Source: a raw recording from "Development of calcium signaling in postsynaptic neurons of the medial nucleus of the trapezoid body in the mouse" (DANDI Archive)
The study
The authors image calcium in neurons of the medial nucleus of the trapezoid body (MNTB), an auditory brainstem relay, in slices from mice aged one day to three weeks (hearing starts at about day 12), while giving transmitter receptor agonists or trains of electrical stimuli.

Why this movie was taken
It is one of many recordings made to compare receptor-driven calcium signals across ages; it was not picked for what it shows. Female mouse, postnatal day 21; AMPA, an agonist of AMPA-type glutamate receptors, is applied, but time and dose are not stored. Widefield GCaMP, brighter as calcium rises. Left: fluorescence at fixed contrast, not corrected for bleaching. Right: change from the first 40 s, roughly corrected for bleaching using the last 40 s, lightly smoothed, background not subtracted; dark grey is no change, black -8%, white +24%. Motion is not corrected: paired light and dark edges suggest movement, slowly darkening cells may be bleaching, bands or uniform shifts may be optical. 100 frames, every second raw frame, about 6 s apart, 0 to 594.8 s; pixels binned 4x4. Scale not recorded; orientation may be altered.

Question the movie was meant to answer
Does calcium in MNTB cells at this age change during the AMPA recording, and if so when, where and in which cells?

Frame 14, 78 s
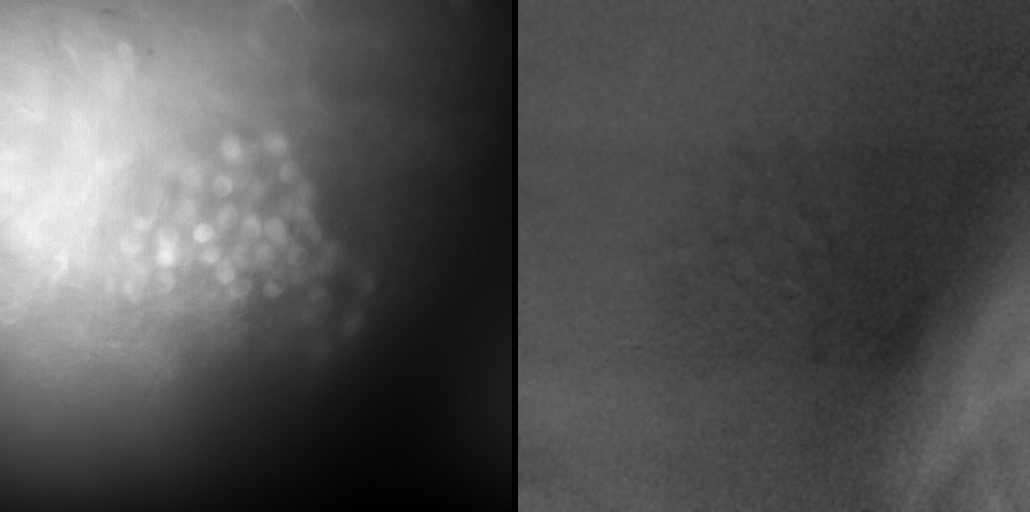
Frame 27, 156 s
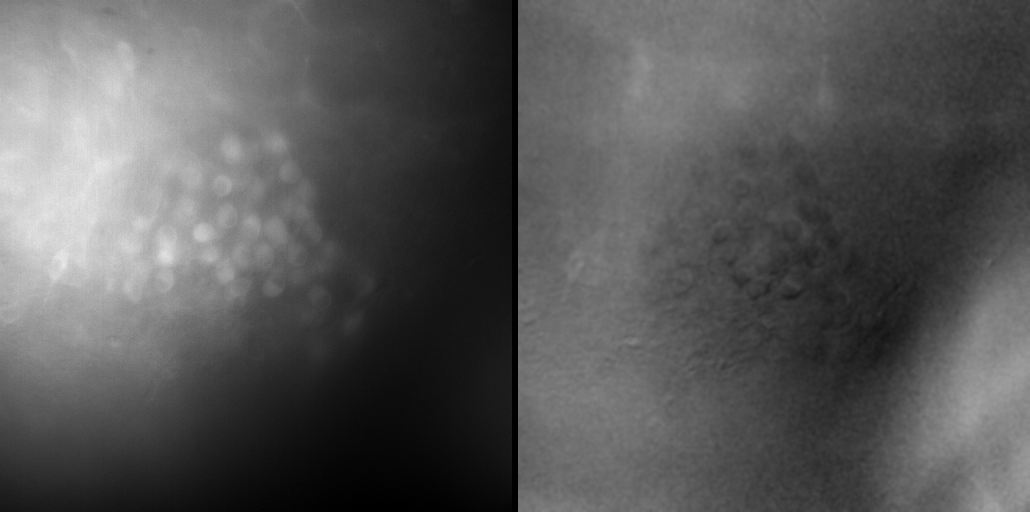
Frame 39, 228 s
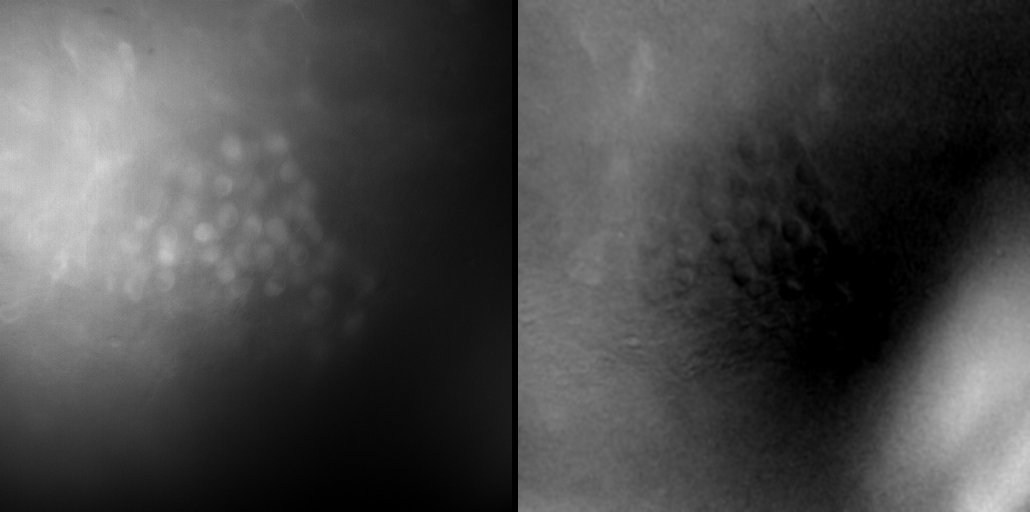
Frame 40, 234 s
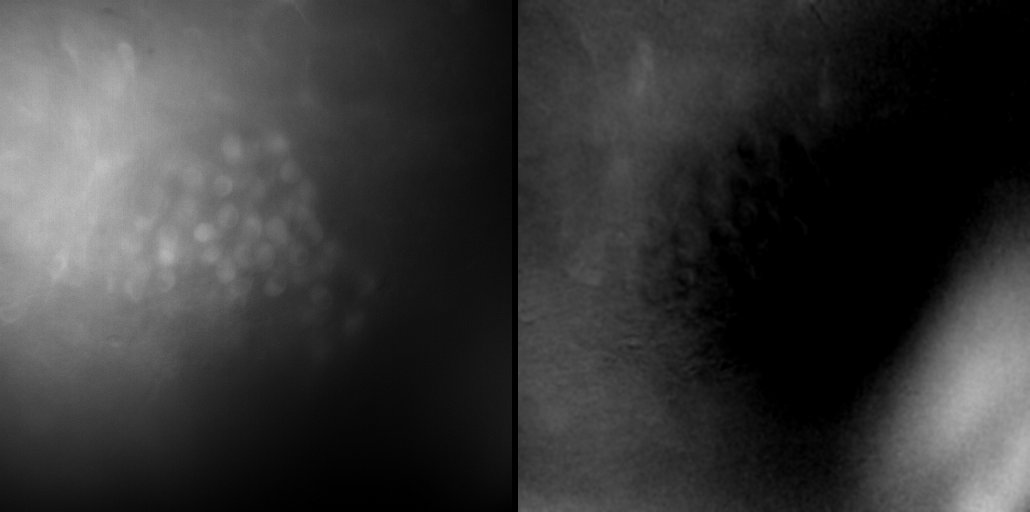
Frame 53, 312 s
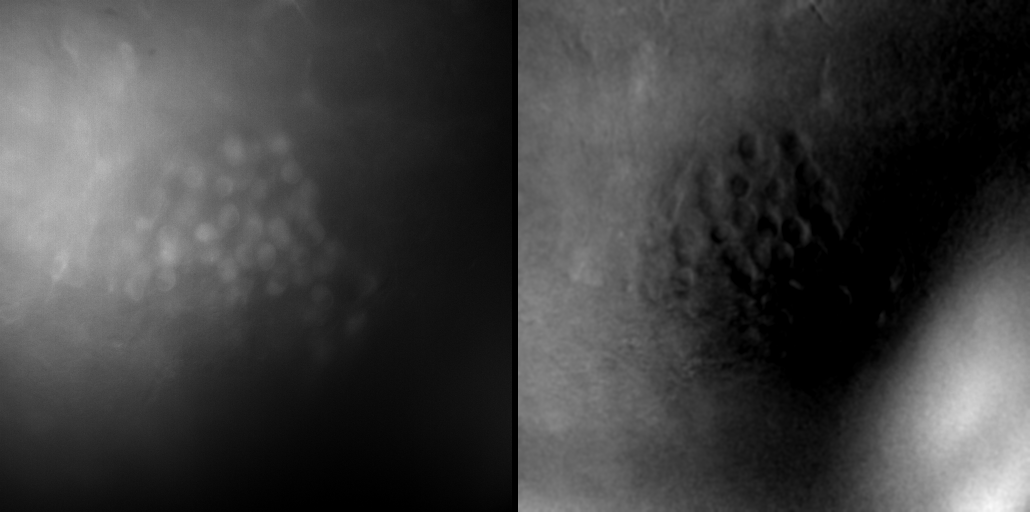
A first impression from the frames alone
Cells and neuropil outside the principal cluster raise calcium minutes before most MNTB somata. Seen: from about 150 s the tissue beside the cluster gains about 5% in raw fluorescence, and cell-like bodies with processes stand out without paired dark edges. Most principal somata gain no more than the haze around them, and most somatic rises come after 366 s. Established: MNTB somata carry strong low-threshold potassium currents, and some glia elsewhere have calcium-permeable AMPA receptors. Inference: glia or other neurons may be the first and easiest AMPA responders in hearing-age MNTB, so a field-average trace would misreport the neurons. Cell identity and drug time are unknown, and a shallower position in the slice could also give the earlier onset.

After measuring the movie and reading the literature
Cells beside a hearing-relay cluster brighten first
In one brain slice from a three-week-old mouse, five bodies beside the main cluster of hearing-relay neurons, and the glow around them, brighten about two and a half minutes into a recording labelled AMPA, while only two bodies inside the cluster join them, four of its 36 measured cells rise later, and the rest show no clear signal above the glow.

What cannot be tested comes first: no drug time, no vehicle, no blocker, no marker and no depth information are in these files. AMPA as the cause, and the identity of the cells, are therefore inferred.

GCaMP here is driven by GlyT2-Cre, so glycinergic neurons in and around the MNTB should glow. About 156 s into the main recording five bodies beside the cluster rise 1.4-2.2% above their own surroundings, reaching half-maximum at frames 27-31, without dark partner edges. Four remain raised at frames 45-55. A lamp change explains 96% of a true brightness step but 70% of this event.

Choosing cells on baseline brightness alone weakens the contrast: 5 of 40 outside blobs against 1 of 36 inside pass 1% (p = 0.20), and 13 of 40 against 2 of 36 pass 0.5% (p = 0.004). By area the difference is large, 6.9% against 0.35% of pixels. Two inside bodies join early: the edge body at frame 32, and (245,258), missed by the blob list, at frame 27 together with the outside bodies. Both have faded by frames 45-55.

The first reader wrote that somata follow minutes later. Only 4 of 36 show a clear late step before frame 78; about 31 show none, although a synthetic 2% rise is recovered in all 36. The claim is narrowed to: outside bodies early, few somata early, few late, most silent.

A second P21 AMPA animal agrees in part. Outside, 5 of 13 blobs respond against 4 of 48 inside (p = 0.016 at 1%; p = 0.15 at 0.5%), but two somata start at about the same time and more strongly, the area test does not separate the two, and 16 of 48 somata step later. The remaining three AMPA movies and the NMDA movie do not settle it.

Neurons fit better than glia given driver and shape. Depth or drug access is the main rival; the early inside body excludes only a purely lateral front.

One consequence is measured here: raw soma discs rise 8.0% and the rings around them 8.2%, so in this recording an unsubtracted soma trace mostly reports haze. Whether this affects the paper's 9.1% P21 average is not shown; DNQX largely abolished its AMPA response.

The passages I read do not describe these neighbours. Leading inhibitory neurons under bath agonist are known in hippocampus; only the place is new.

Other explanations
Depth or drug access (30%). For: one-sided location, outside onsets spread over frames 27-31. Against: an inside body starts at frame 27 with flat neighbours, so a purely lateral front fails; depth is untested.
Spontaneous or network activity unrelated to AMPA (10%). For: no drug time. Against: abrupt joint onset in two AMPA recordings.
Glia expressing GCaMP (8%). For: some glia carry AMPA receptors. Against: driver line and neuron-like shape; leak expression untested.
Illumination or focus (7% for the bodies; part of the haze may be lamp). For: real brightness steps at frames 39-40 and 60-61; sharpness falls slightly (2.37 to 2.28-2.33). Against: gain-plus-offset explains 96% of the 39-40 dip but 70% of the 25-29 rise; soma pattern correlation 0.994-0.997.

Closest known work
Nearest that I opened: PMC12839610 (passages). In hippocampal culture and adult rat slices a minority of GABAergic neurons with calcium-permeable kainate/AMPA receptors responds to bath agonist or depolarisation tens of seconds before the rest (about 80 s with domoic acid in slice). Same: a minority of inhibitory cells leads. Differs: region, agonist, tested receptors; here identity and receptors are untested and all labelled cells share the GlyT2 driver. Left as new: only the place, i.e. bodies beside the MNTB.
PMC13679670 (opened): same data, MNTB somata only.
PMC8222826, PMC12509198 (search abstracts only): AMPA receptors in NG2 glia / oligodendrocyte precursors.
PMC6584069 (search abstract only): mouse superior paraolivary neurons; no AMPA calcium imaging.

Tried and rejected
Came out against or weak: the >1% count in the main movie (p = 0.20); the >0.5% count (p = 0.15) and the area test in rec_16244223. Each movie passes one threshold and fails the other, and both thresholds were my choice. My first list of outside bodies was chosen by response; replaced by baseline-chosen blobs. Cluster outlines are hand-drawn. Additive soma-minus-surround test gave several soma onsets at frame 27; ratio traces show only 0.2-0.7% for one frame, so I call these doubtful, not absent. The call-33 rank tests are not relied on: in rec_16244223 early hits are movement, in the main movie late ones follow brightness steps. Injection test in rec_16244223 recovered only 35 of 48, so somata there may be missed.
Could processing have made it? Not projection or frame averaging: each frame is a single widefield plane. Widefield blur does mix depths, so the haze and depth order could be affected. Taking every second raw frame (about 6 s) hides order below 6 s. 4x4 binning is too fine to matter. Clipping affects 0.8% of the outside field. Display gamma is uncertain; a linear scale fits best (slope 1.04), and three gammas gave the same lamp result.

